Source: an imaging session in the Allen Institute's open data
# A visual circuit that surges most when the mouse runs after a rest

When a mouse runs, its visual cortex becomes more active. This is often described as a switch with one setting for sitting and another for running. The 1,136 excitatory neurons described here had more than two settings. When the mouse set off after a long rest, their activity more than doubled. When it set off after a pause of a few seconds, still aroused from its last run, the rise was less than half as large, although the running was as fast. Part of the extra activity then wore off while the mouse kept going.

The effect could be seen because this animal had a varied hour. It ran in bouts, sat for twenty minutes and grew drowsy, and later ran for almost seven minutes without a real break. Its eyes wandered too. Through all this the cells kept their preferred orientations. How strongly they fired, and which of them fired, depended on the animal's recent past, on the size of the stimulus and on where the eye was pointing.

## The circuit and the experiment

The cells lie in primary visual cortex at a nominal depth of 242 to 322 micrometres, around the border of layer 2/3 with layer 4. In general, layer 4 receives the eye's signal from the thalamus and passes it up to layer 2/3, whose pyramidal cells combine it with input from their neighbours and send it to other cortical areas. Local inhibitory cells, and fibres releasing acetylcholine and noradrenaline, regulate how much gets through. Those regulators were not recorded, so every mechanism proposed below is an inference.

The mouse was a 15-week-old female whose excitatory neurons made the calcium indicator GCaMP6s. She was head-fixed, free to run, and had no task. A two-photon microscope in the Allen Institute's V1 Deep Dive project imaged six planes, six times a second. Many neurons showed up in several planes, and each is counted once here. "Activity" means firing estimated from calcium, after removing the glow of the surrounding axons and dendrites, the neuropil.

The screen showed drifting gratings, either full-screen or in a patch 30° across, as well as flashed spots, photographs, a repeated film and five minutes of plain grey. The film drove 75% of cells repeatably. Patch gratings revealed tuning in 45% and full-screen gratings in 32%, and 33% distinguished among the photographs. Spots located a receptive field, the part of the screen a cell responds to, in 23%. These fields formed an orderly map spanning roughly 25° horizontally, and about half were centred inside the patch.

## The boost from running is largest after a rest

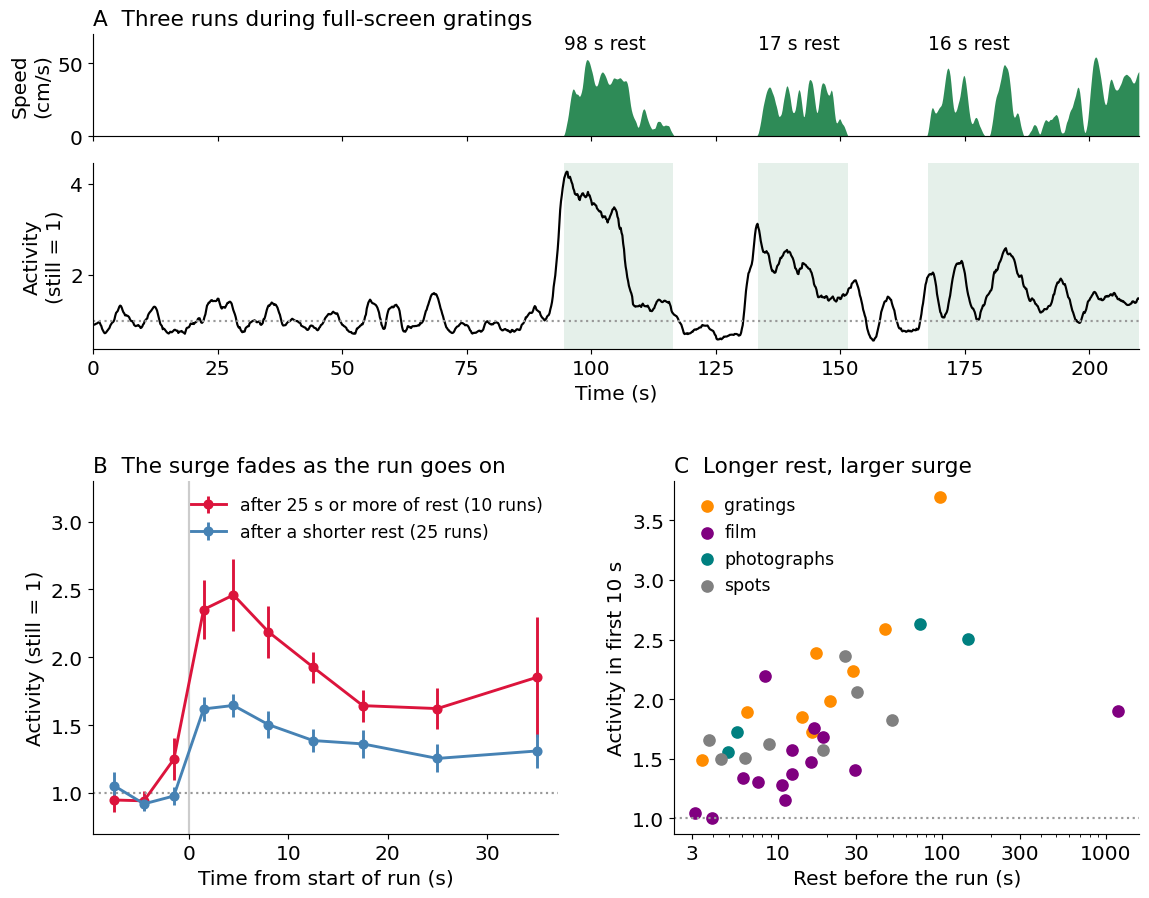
*A: the session's largest surge and the two runs that followed. B: means and standard errors across runs. C: one dot per run. Activity is relative to sitting still in front of the same kind of stimulus.*

The population rose at nearly every one of 35 starts, and 90% of cells were more active in the first ten seconds of running than at rest. The size of the rise followed the preceding rest. After rests under 10 seconds, activity reached 1.5 times its still level. After rests of 25 seconds or more it reached 2.3 times (rank correlation with rest length, 0.68). The relation held within the gratings alone and within the film alone. The single twenty-minute rest, which ended in a slow walk, was followed by a rise of only 1.9 times.

The cells were not reporting a more vigorous run. Speed averaged 19 cm/s after the short rests and 16 cm/s after the long ones, and it did not predict the surge. The link with rest changed little when the moments around rapid eye movements were left out. After one 73-second rest the gaze barely moved, and activity still rose 2.6-fold. Movement of the brain under the microscope is an unlikely cause, because 23 seconds of running in front of a grey screen, mostly in mid-run, left activity near its resting level. That brief sample also suggests that running amplifies visual input more than it drives these cells by itself.

The cells need not be keeping time, because a longer rest also let arousal sink further. The pupil, a gauge of arousal, was equally wide during both kinds of run. But it started from 81% of its usual running diameter after short rests and from 66% after long ones. The amount by which it widened predicted the surge about as well as rest length did, and the two went together too closely (correlation 0.74) to be told apart.

Part of the boost then faded. In 14 runs lasting over half a minute, activity fell from 1.84 times the still level in the first ten seconds to 1.47 times at 20 to 40 seconds, with no drop in speed or pupil size. It fell in 12 of the 14, and it was still about 1.4 times after more than a minute of running. The fading is less secure than the effect of rest: away from eye movements it was smaller and no longer statistically clear.

The cells may thus receive a lasting boost plus a passing one that grows with the jump in arousal. Other work offers a matching pair of signals. Cholinergic axons in mouse visual cortex stay active throughout a walk, while noradrenergic axons begin to decline after it starts (Reimer and colleagues, 2016). Cortical astrocytes respond to the change in arousal more than to its level (Reitman and colleagues, 2023). My guess is that the passing part reflects a noradrenergic jolt, which is larger when the animal has had time to settle. Synapses that tire during a run and recover during rest would explain it equally well.

## In the still mouse, a screen full of stripes adds no net activity

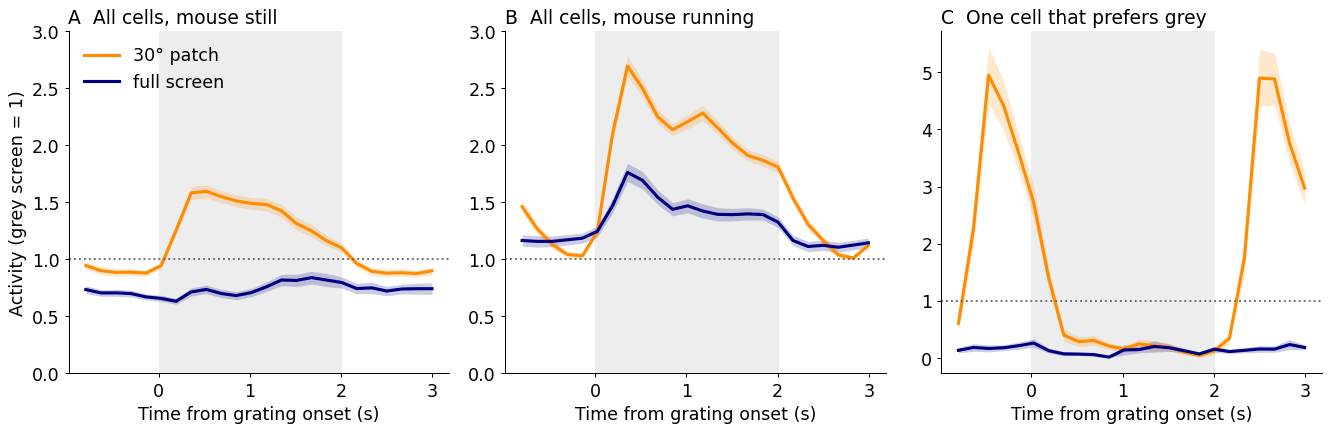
*Shading marks the two-second grating. The dotted line is activity during the five minutes of grey. The cell in C is described under the unusual cells below.*

While the mouse sat, the small patch raised population activity to 1.38 times its grey-screen level. Full-screen gratings, which cover the same region and much more, held it at 0.74 times, or 0.9 if the neuropil's glow is removed more strictly. The population showed almost no response to their onset, and it stayed low through the one-second gaps between them. Differences in alertness do not account for this, since trials with similar pupil sizes gave 1.42 and 0.73. The contrast was sharpest among cells looking at the centre of the patch, which reached 2.9 times their grey level with the patch and only 0.85 with the full screen.

The quiet population still carried a message. About 9% of cells were measurably tuned in this condition, and the population pattern identified which of twelve directions was shown on 64% of held-out trials, against 8% by chance. A few cells fired more while the background fell.

This is a strong form of surround suppression, in which stimulation around a receptive field weakens the response to its centre. In mouse layer 2/3 it is known to involve somatostatin interneurons, which pool excitation over a wide area and inhibit pyramidal cells (Adesnik and colleagues, 2012). They are the probable source here.

Running has been reported to weaken this suppression markedly (Ayaz and colleagues, 2013). These cells give only partial support. Running did restore a net response to the full screen, lifting activity to 1.47 times the grey level, against 2.13 for the patch. But among tuned cells, responses to the best direction roughly doubled for both sizes. The full-screen response was 45% of the patch response at rest and 50% during running. For the cells carrying the signal, running mainly multiplied the response and left the preference for small stimuli in place.

## Cells keep their orientation while the responding group changes

The patch gratings were shown twice, about 35 minutes apart. The mouse sat through most of the first block and ran through all of the second. The number of clearly tuned cells grew from 215 to 388, yet the original 215 shifted their preferred orientation by a median of only 9°. Of these, 89% stayed within 30°, where chance would give 33%. Full-screen preferences were as steady, moving 7° over 44 minutes. Even cells whose full-screen tuning became too weak to count mostly kept their old preference (76%).

Stimulus size changed the responding group far more than behaviour did. In all, 274 cells were measurably tuned only to the patch, 130 only to the full screen and 238 to both. The pattern of tuned responses across cells correlated at about 0.7 between sitting and running, after allowing for noise, but at only about 0.35 between the two sizes. Cells that answered both sizes agreed on orientation, to a median of 9°.

The likely reason is that two properties have different sources. A cell's orientation is set by the arrangement of its excitatory inputs, which should change little in an hour. Whether those inputs bring it to fire probably depends on how much of its receptive field the stimulus covers and on inhibition from the surround, both of which can differ from cell to cell.

## A few degrees of gaze change which cells answer the film

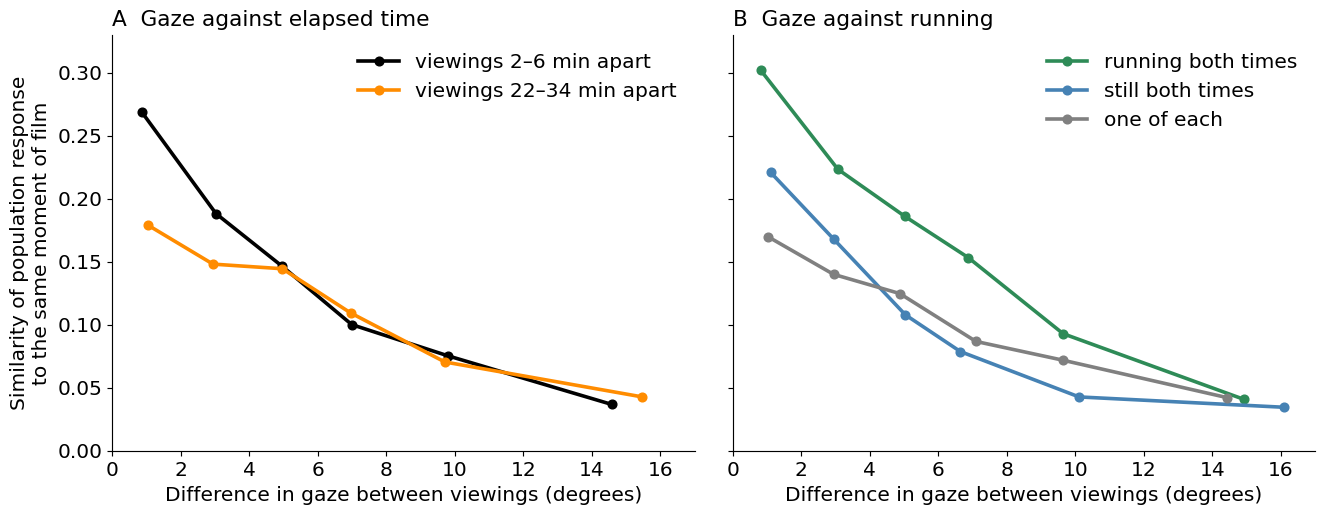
*Similarity is the correlation, across cells, between responses to the same half-second of film on two viewings. Gaze is horizontal eye position. The two curves in A are not matched for running.*

The two-minute film played eight times, once with a long interruption, and at first sight the population answered it rather differently each time. The largest identified cause was the eye. Receptive fields moved across the screen with the pupil, and by that yardstick the gaze ranged over about 17° horizontally during the film.

When the eye was within 2° of its position on an earlier viewing, the two population responses correlated at 0.21. This is modest because single half-second responses are noisy, but unrelated moments of film gave about zero. When the gaze differed by more than 8°, as it did in a quarter of comparisons, the correlation fell to 0.06. Similarity declined with gaze difference in all 28 pairs of viewings, and it did so whether the mouse was still or running. Taken one at a time, gaze accounted for 28% of the variation in similarity, pupil size for 10%, running for 6% and elapsed time for about 1%.

The mechanism is probably plain geometry. The most sensitive part of a receptive field here was only about 10° wide, the size of one flashed spot, so a shift of that size hands each cell a different piece of the scene. A drifting grating looks much the same after such a shift, which may be one reason grating preferences looked so steady.

Responses to films are known to change over weeks more than responses to gratings do (Marks and Goard, 2021), and changes in behaviour can contribute to such apparent drift (Sadeh and Clopath, 2022). In this session gaze imitated drift within minutes. With horizontal gaze matched, viewings a few minutes apart correlated at 0.27, and viewings about half an hour apart at 0.18. But the distant viewings far more often paired a running mouse with a still one (72% of comparisons against 30%), and allowing for running halved the gap. The remainder could not be separated from changes in pupil size and vertical eye position, so it is not clear that the circuit itself changed.

## The neuropil has orientation patches that the cells barely follow

Neighbouring cell bodies had almost unrelated preferences. With patch gratings, close neighbours differed in orientation by 42° to 44° on average, and distant pairs by the 45° expected from chance. This is the familiar salt-and-pepper arrangement of rodent cortex.

The neuropil between them was more orderly. Different regions leaned towards different orientations, and the resemblance between two locations faded over about a quarter of the imaged field's width. The bias was small, about a seventh of the neuropil's average response to the patch. It nevertheless recurred between the early and late patch blocks (correlation 0.29) and between patch and full-screen gratings (0.31), where shuffled trials rarely exceeded 0.17. The patch's edge therefore cannot be its only cause. Tuned cells sided with their local neuropil only 52 to 54% of the time, against 50% by chance.

Weak clustering of tuning has been found in mouse visual cortex before (Ringach and colleagues, 2016). One guess is that the axons arriving in each region carry a slight shared bias, which each cell overrides by choosing its own inputs. A duller reading remains open. The branches and blurred light of a few strongly driven cells could colour their surroundings, and the cell bodies' summed responses did predict part of the pattern. With full-screen gratings, the pattern also agreed poorly between coarse and fine stripes.

## With nothing to see, cells burst together when the mouse is drowsy

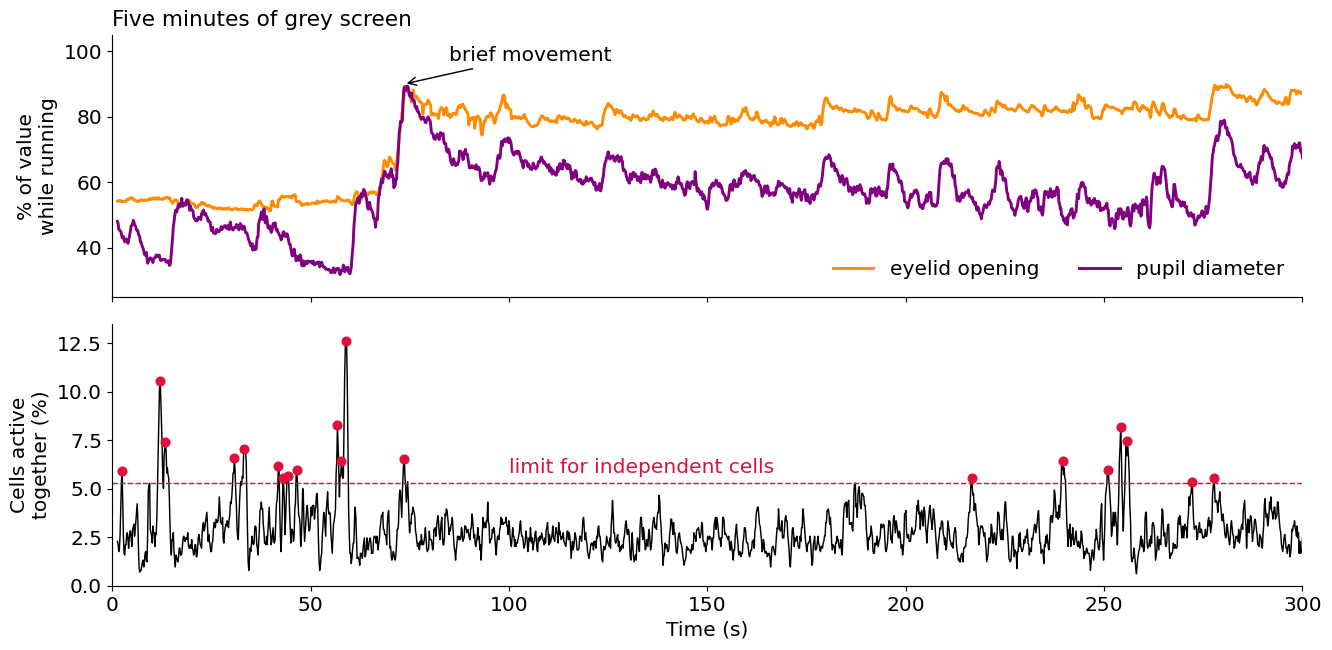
*Red dots mark bursts, moments when more cells were active within half a second than independent firing would produce.*

The grey period caught the circuit changing state. For the first minute the eyelids were about half closed, and the pupil was at 43% of its running diameter. The population produced 12 bursts in that minute. The largest recruited 13% of cells, against under 3% at a typical moment. Then the pupil widened, the mouse moved briefly and the eye opened. A following stretch of two and a half minutes held just one burst. Bursts returned as the pupil narrowed again, this time with the eyelids open, so lid closure was not their cause. Of 20 bursts in all, 17 fell in the third of the time when the pupil was smallest.

Drowsiness changed the timing of activity much more than its amount. Mean activity was 22% higher in the drowsy minute than in the alert stretch, while the average correlation between cells was about seven times higher (0.021 against 0.003). The neuropil surged with the bursts, and removing its glow more strictly erases the difference in amount and shrinks both correlations, but leaves them fivefold apart. Arousal thus did not simply turn these cells up. With nothing on the screen, waking made them nearly independent and no more active. This fits the known growth of slow, shared cortical rhythms as the pupil constricts, probably because the modulators that keep cells out of step are withdrawn.

Spontaneous activity bore only a faint trace of visual tuning. Pairs of cells with similar film responses tended to fluctuate together on grey, even allowing for their distance apart, but the relation was very weak (correlation 0.04, and 0.03 for gratings). Both values lay well beyond chance, as expected if similarly tuned cells are connected or share inputs. Five minutes of sparse firing will underestimate the relation, and it gives no grounds for saying that the circuit replayed what it saw.

## Unusual cells signal a blank screen or a moved eye

Thirty-six cells, about 3%, were more active between patch gratings than during them. They were also about three times as active as the typical cell on plain grey. The clearest, shown in panel C of the grating figure, fell to a fifth of its grey-screen activity during the patch and was suppressed by all twelve directions. It rebounded to 3.6 times that level in the gaps. When a grating was omitted it kept firing, so it signalled the continued absence of pattern. Another cell looked similar on ordinary trials but fell quiet when a grating was omitted. That one signalled the disappearance itself.

The first cell also suggests that wide stimuli have a lingering effect. After a patch it recovered within half a second. After a full-screen grating it stayed almost silent through the whole gap, although the screen was equally grey. A plausible account is that such cells have a steady drive which untuned inhibition interrupts, and that wide stimuli leave behind a suppression lasting more than a second, perhaps built up over the whole block.

Two other cells responded to a single rapid eye movement during the grey period, and stayed active for about 15 and 30 seconds. On average they also became more active after 52 other large eye movements in the same direction, and not after movements the opposite way; two further candidates failed this test. They might carry an eye-position signal. They might instead be adapting slowly to something the movement brought into view, although their place in the map points well inside the blank screen. Either way, some activity that looks spontaneous on a blank screen follows the eye.

## How far this goes

These measurements come from one hour in one mouse, which chose for itself when to run and when to doze. The effect of rest draws on 35 starts, and the drowsy bursts on little more than one episode. The two grating sizes came in separate blocks, and nearly all running with the patch came late in the session. Calcium also misses some spikes and exaggerates bursts, so the ratios are not exact ratios of firing rate. Within those limits, knowing the picture and the running speed was not enough to say what these neurons would do. It also mattered where the eye pointed and what state the animal had just left.

